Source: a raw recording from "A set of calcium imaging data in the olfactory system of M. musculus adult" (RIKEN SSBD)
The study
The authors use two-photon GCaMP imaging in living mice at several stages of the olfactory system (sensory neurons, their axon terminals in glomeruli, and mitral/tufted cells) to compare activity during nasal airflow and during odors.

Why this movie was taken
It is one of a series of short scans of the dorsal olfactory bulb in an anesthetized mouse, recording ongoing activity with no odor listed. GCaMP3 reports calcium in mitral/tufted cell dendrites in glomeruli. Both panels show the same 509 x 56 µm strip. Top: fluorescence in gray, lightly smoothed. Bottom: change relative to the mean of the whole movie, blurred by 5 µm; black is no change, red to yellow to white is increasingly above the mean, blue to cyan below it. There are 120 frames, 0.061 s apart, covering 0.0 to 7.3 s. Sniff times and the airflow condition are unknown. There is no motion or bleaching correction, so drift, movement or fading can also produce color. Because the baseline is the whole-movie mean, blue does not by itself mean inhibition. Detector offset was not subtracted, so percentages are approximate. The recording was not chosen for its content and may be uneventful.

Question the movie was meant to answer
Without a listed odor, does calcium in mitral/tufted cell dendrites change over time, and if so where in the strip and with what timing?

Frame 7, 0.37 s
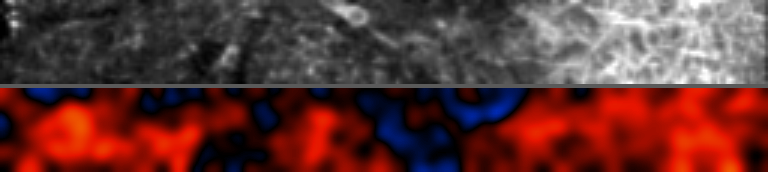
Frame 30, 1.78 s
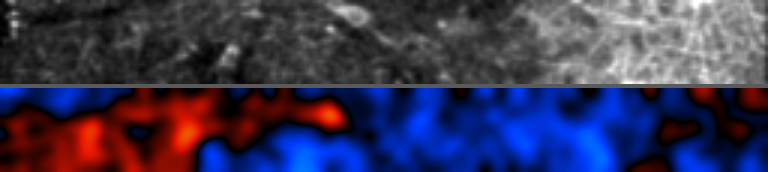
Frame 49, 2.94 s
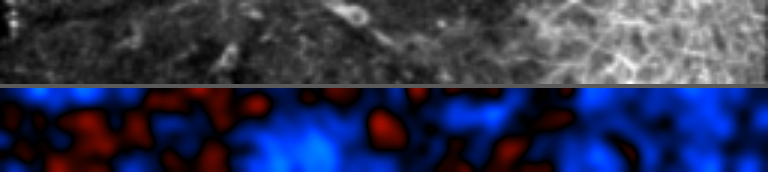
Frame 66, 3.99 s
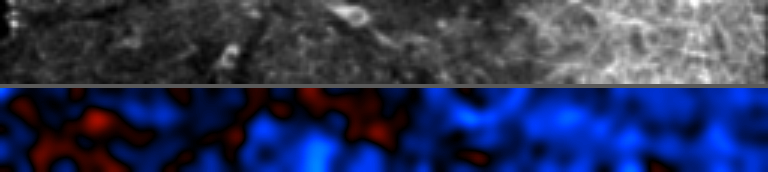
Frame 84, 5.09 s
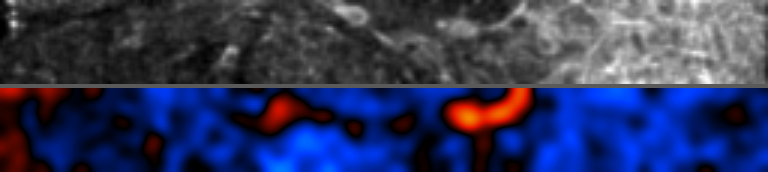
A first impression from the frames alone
One cell produces two slow calcium plateaus, without the breathing-like rhythm and without visible recruitment of the tuft it reaches. Seen: the body and about 60 µm of process rise from near-invisible to clearly traced at about 0.43-1.7 s. They do so again, more strongly, at about 4.1-6.2 s, while the adjacent ring soma keeps its place and outline. The second event ramps over about 0.7 s and holds near its peak from about 4.8 to 5.2 s, so it looks like a ramp and plateau rather than a brief spike response. Known: external tufted cells can burst intrinsically, and mitral and tufted cells can show long-lasting depolarizations driven through the glomerulus. Inference: a glomerulus-wide depolarization should also raise the tuft, and it does not visibly do so. The cell may therefore be intrinsically driven, wired to a glomerulus outside the plane, or its share of the tuft may be hidden by high resting fluorescence.

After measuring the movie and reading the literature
One cell's slow calcium surges lack surrounding rhythm
In an anesthetized mouse's smell center, one cell brightened slowly twice about 4 seconds apart while nearby tissue pulsed faintly 2.7 times a second, and one cell in another recording did much the same; the cause is unknown.

What could not be tested comes first: no voltage, drug, sniff or depth data exist here, so cell type and cause are inference. One measurement also went against the claim. In the first of two surges, the tuft nearest the cell rose with it, 0.075±0.024; in the second it did not clearly do so, 0.019±0.014.

Neuropil in this strip pulses at 2.72 Hz, presumably with breathing or airflow. One cell between the ring soma and the bright tuft instead brightens twice, by about 49% and 71%, peaking at 0.86 and 4.85 s. The outline drawn from the second surge also lights up in the first. Shifts stay within a quarter pixel, sharpness does not follow the cell, and the process leads the body by about 0.12 s. This is calcium in a cell, not a cell moving into focus.

"Two plateaus" overstates it. Only 1 of 2 surges holds, for about half a second. Allowing for an assumed 0.5 s indicator decay, drive lasts about 0.4 and 0.9 s. That would fit spike trains, which were not seen directly.

The missing rhythm is well supported: 0.0006±0.0019 in the cell against 0.0160±0.0013 in the glomerulus. This means no rhythm above the surround; the process may hold a weak residue.

The tuft claim is partly supported. Whole-tuft change is 0.020±0.013 and -0.005±0.009 in the two surges, so the stronger surge was not accompanied by the tuft. One fine filament at its border follows the process in 2 of 2 surges, r=0.75 and 0.80, above both nulls. The cell probably sends a branch there, while its thick process leaves the strip.

Of two other testable strips, one has a comparable cell: two 79% surges 3.4 s apart, no detectable 2.85 Hz component, and no dependence on saturated pixels or focus, though with weak shift correlations. The other has none. The count is 2 cells and 4 surges in 2 of 3 strips. Nothing wider is claimed, and one interval per cell does not show periodicity.

Prolonged firing of single tufted-type cells is the best reading. Intrinsic bursting, selective synaptic or centrifugal drive, an out-of-plane glomerulus and an unhealthy cell all remain open. Ordinary theta bursting, about 3.3 per second in slices, is too fast alone.

The nearest opened paper found that 863 of 1,278 tufted and 315 of 1,770 mitral cells were sniff-locked in anesthetized mice. Unlocked cells are therefore ordinary; what may be new is only the slow, large surges. The source paper was not found and two key slice papers could not be opened.

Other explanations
1. FOCUS OR MOTION (0.04). For: cell nearly invisible at baseline; tiny 2.7 Hz motion; weak shift correlation in movie 30. Against: shifts under 0.1 px SD, no focus correlation in either movie, process leads body.
2. LONG-LASTING DEPOLARIZATION SHARED BY THE TUFT (0.12). For: branch enters the tuft edge; nearest tuft +0.075±0.024 in event 1; calcium may miss subthreshold depolarization. Against: event 2 gives -0.005±0.009 for the whole tuft although that surge is larger.
3. HOME GLOMERULUS OUT OF PLANE (0.25, compatible with the best explanation). For: the thick process leaves the strip's top edge at x about 527. Against: the correlated filament at the tuft border.
4. ORDINARY THETA BURSTING of external tufted cells (0.1 as the full account). Slice bursts run at 3.3 per s, as quoted in PMC3166066; surges about 4 s apart need something slower. GCaMP3 blur alone would not hide it, since neuropil at 2.7 Hz is resolved.
5. NON-NEURONAL CELL (0.03). Shape and labelling speak against it; inference only.
6. UNHEALTHY OR ANESTHESIA-DRIVEN CELL (0.15, compatible). Movie 30's cell shows it is not unique, but does not exclude this.

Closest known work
NEAREST: PMC7378796 (opened): two-photon GCaMP6f of resting tufted and mitral cells in anesthetized mice; significant sniff-locking in 863 of 1,278 tufted and 315 of 1,770 mitral cells, so unlocked cells are common. Left as new: large surges of about 2 s recurring after about 4 s in single cells beside rhythmic neuropil; not described in the passages read.
PMC4254087 (opened): rat mitral cells burst asynchronously between neighbours, but for >100 s and mostly with respiratory rhythm inside bursts.
PMC3578271 (opened): mouse juxtaglomerular cells; resting spikes respiration-locked in 12 of 13; no spontaneous glomerular neuropil transients except with deep breaths.
PMC3166066 (opened): spontaneous bulb firing persists after nerve block; 67% of units respiration-locked.
PMC7244196 (opened): infra-slow synchronous bursting, but in accessory bulb.
PMC6620393 (opened): slice tufted cells; cites long-lasting depolarizations.
PMC6597857 (opened), PMC3610170 (opened): inhalation-linked calcium; slow unlocked surges not found in passages read.
PMC6793566 and PMC6772924 (external tufted bursting; long-lasting depolarizations): attempted, not available.

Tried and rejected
Repeated frames: none. Motion or focus as cause: not supported in either movie. Rhythm in the cell: raw correlation 0.83 with neuropil reflects surrounding tissue and vanishes after subtraction, apart from a possible weak residue in the process. Whole-pixel partial correlation was uninformative: tuft maximum 0.67 is below the shift-null 95th percentile 0.85; the branch was retested with local background and two nulls. My first tuft test covered event 2 only; testing event 1 found the nearest-tuft rise. The second neurite is negatively correlated with the cell (r=-0.70) and the ring soma falls in event 2; two slow cycles can align by chance, so no inhibition is claimed. Saturation clipping in movie 30: excluded by using unsaturated pixels. Sniff phase of onset: not testable.
PROCESSING. The supplied movie is smoothed, gamma-coded, 8-bit and without offset subtraction: percentages are approximate and low values may be clipped. I undid gamma and used the gray panel, not the dF/F panel, so the whole-movie-mean baseline cannot create the surges. Smoothing over time cannot explain cell-shaped events while 2.7 Hz is resolved nearby. Surround subtraction can remove true rhythm shared with neuropil, so zero rhythm means none above the surround. Seven-second excerpts limit all statements about interval. The strip is one plane, so the arbor is incomplete.

